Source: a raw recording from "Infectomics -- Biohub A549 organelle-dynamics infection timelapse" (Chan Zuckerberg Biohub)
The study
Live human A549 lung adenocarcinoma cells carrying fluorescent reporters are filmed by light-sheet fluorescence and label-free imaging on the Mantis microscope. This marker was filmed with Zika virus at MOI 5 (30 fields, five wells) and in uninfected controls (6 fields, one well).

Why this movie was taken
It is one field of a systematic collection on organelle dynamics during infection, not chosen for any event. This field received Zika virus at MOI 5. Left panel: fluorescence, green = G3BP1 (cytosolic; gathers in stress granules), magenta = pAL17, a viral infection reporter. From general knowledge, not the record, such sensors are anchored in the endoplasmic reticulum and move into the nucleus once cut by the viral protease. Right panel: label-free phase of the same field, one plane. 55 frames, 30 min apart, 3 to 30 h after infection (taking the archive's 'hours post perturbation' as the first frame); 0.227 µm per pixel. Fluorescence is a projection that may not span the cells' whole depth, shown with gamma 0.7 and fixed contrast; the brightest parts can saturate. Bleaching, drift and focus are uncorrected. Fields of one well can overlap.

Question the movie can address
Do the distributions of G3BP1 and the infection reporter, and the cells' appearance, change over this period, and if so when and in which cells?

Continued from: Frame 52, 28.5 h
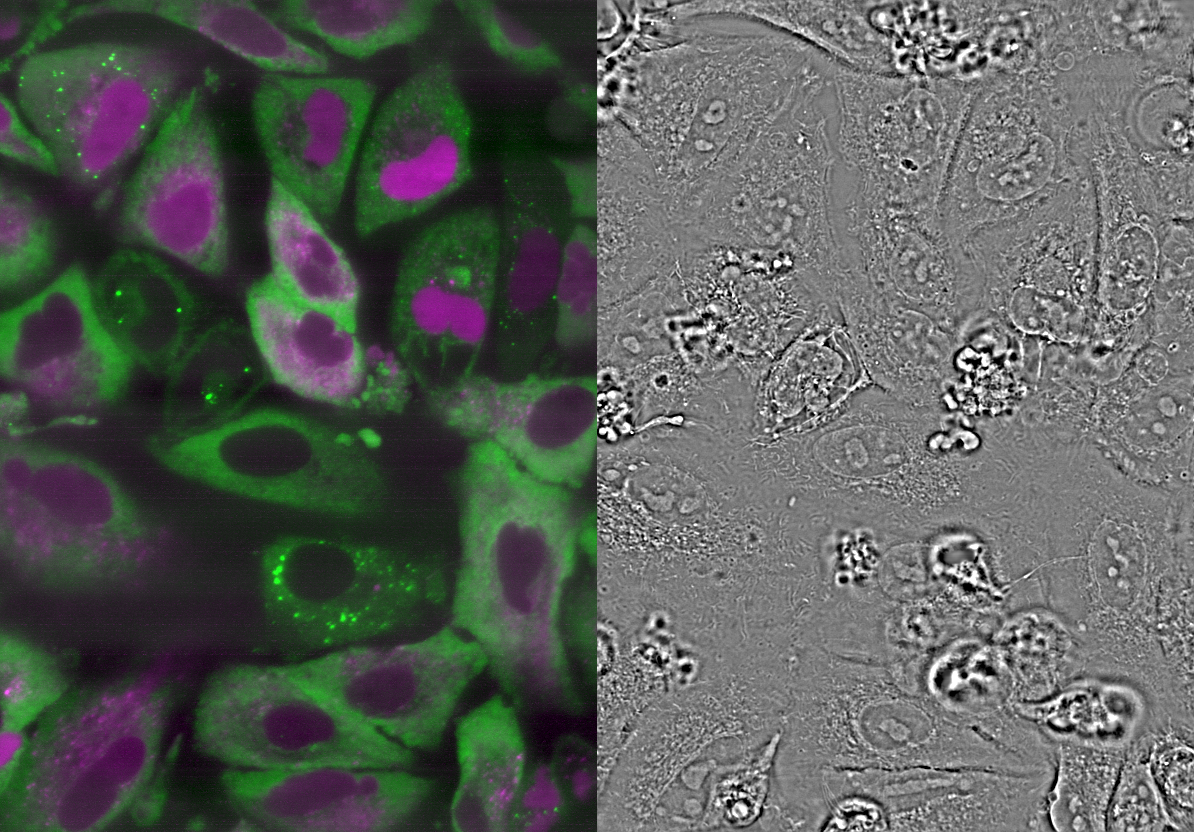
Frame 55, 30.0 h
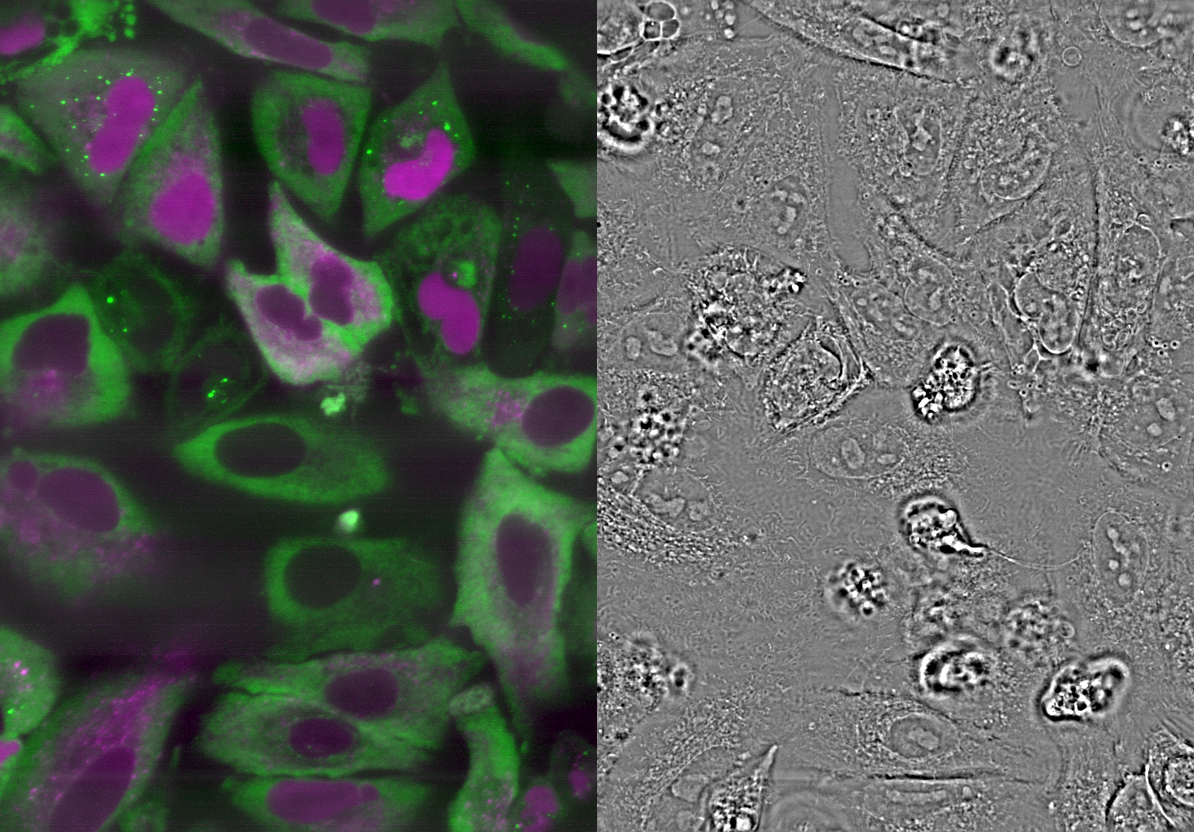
Stress granule assembly reverses within half an hour in the reporter-poor lower-central cell: its foci are gone by 29.0 h, and G3BP1 stays diffuse through 30.0 h. The whole episode lasted under an hour, so any translation arrest I inferred at 28.5 h was probably brief. In hepatitis C-infected cells, granules oscillate as PKR phosphorylates eIF2α and GADD34 helps reverse it. A similar cycle is possible here, but one pulse does not prove oscillation or infection.

An upper-central cell with a bright pAL17 nucleus starts the response instead, with peripheral foci by 29.0 h that persist as its nucleus becomes notched around a pAL17-bearing region by 30.0 h. The bilobed-nucleus cell keeps its G3BP1-rich body and now shows vacuoles, recalling earlier doomed cells, but it has not collapsed.

The upper-left granules persist, while the dark-nucleus cells and recent daughters stay spread. At 30 h, infection and stress therefore remain unsynchronised between cells.

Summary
Zika virus replicates on ER membranes, where its protease should release pAL17 into the nucleus. G3BP1 condenses with stalled mRNAs when stress blocks translation. Early on, these A549 cells keep dividing and spreading with diffuse G3BP1. Nuclear pAL17 starts to climb at about 6 to 6.5 h in three non-dividing left and upper cells and has nearly doubled by 8.0 h, before any sustained granules. The first clear G3BP1 foci form in one of these cells at 10.0 h, and it dies by 14.0 h. One central cell more than doubles its nuclear pAL17 between 10.0 and 13.0 h while its partner stays dark, which is strong evidence for cleavage. From then on, cells with bright nuclei increasingly form foci or vacuoles, and many collapse abruptly into blebs, especially between 19.5 and 24 h. One vacuolated bright-nucleus cell still divides at 15.0 h, but one daughter is dead by 19.5 h. The central cell survives until about 28 h. Foci are not a fixed state: several cells lose them within an hour or so before collapsing, whereas upper-central and left cells dissolve theirs by about 25 h and live on. Dark- or dim-nucleus cells mostly survive and some still divide. At 30 h, neighbouring cells therefore remain at different stages.

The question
Yes, and unevenly between cells. G3BP1 is smooth at 3.0 h and in nearly all cells at 8.0 h, forms foci in one cell at 10.0 h and several by 15.0 h, and does so in others through 30.0 h. Nuclear pAL17 rises from about 6 to 6.5 h in the first cells, by 13.0 h in the central cell, and after 25 h in two upper-left cells. Phase shows vacuoles from 10.5 h and widespread blebbed remains by 21.0 h. Two overlapping uninfected fields of one well, examined at intervals to 30 h, keep smooth G3BP1, mostly dim nuclei and dividing cells, with only isolated blebbing, while an infected field from another well shows bright nuclei, foci, vacuoles and blebs. The changes as a group are therefore associated with infection. The cause in each cell is still unproven: mitosis redistributes pAL17, reporter-poor cells may hide infection, and one cell in the other infected well already held foci at 3 h and lost them by 5.5 h.

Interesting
1. A body holding G3BP1 and pAL17 indents the nucleus of the central cell from about 15 to 16.5 h until it dies, and similar bodies appear in its neighbours. A lower-left cell builds a compact G3BP1 mass even earlier, at 11.0 h, which loosens and reforms. G3BP1 gathers at Zika double-stranded RNA in other cells (PMC6613768), so these may be replication sites, or aggregates. I am confident they exist, but not of their identity; staining for NS3, double-stranded RNA and TIA1, or correlative electron microscopy, would test this.

2. Foci in the reporter-poor lower-central cell last under an hour (seen only at 28.5 h), whereas two reporter-poor cells left of centre hold them from 13.5 to 14.5 h until 30.0 h. This could reflect transient PKR signalling versus sustained stress, or two kinds of body: A549 cells given double-stranded RNA form RNase L-dependent G3BP1 bodies rather than stress granules (PMC10830107). The difference in timing is clear, the cause speculative; faster imaging with translation and phospho-eIF2α readouts, in PKR- and RNase L-knockout cells, would help.

3. In the right-central, upper-left-corner and one lower cell, foci fade before the cell collapses at 20 to 21 h. Loss of RNA, renewed translation or failing cell physiology could each cause this. The order is clear in these three cells, but the cause is a guess; a caspase reporter filmed with G3BP1 would test it.

4. The central pair diverge: one cell's nucleus fills and it dies about 15 hours later, while its partner stays dark and divides by 26.0 h. Delayed infection or interferon protection is possible, with low confidence; viral RNA staining and JAK inhibition could distinguish them.

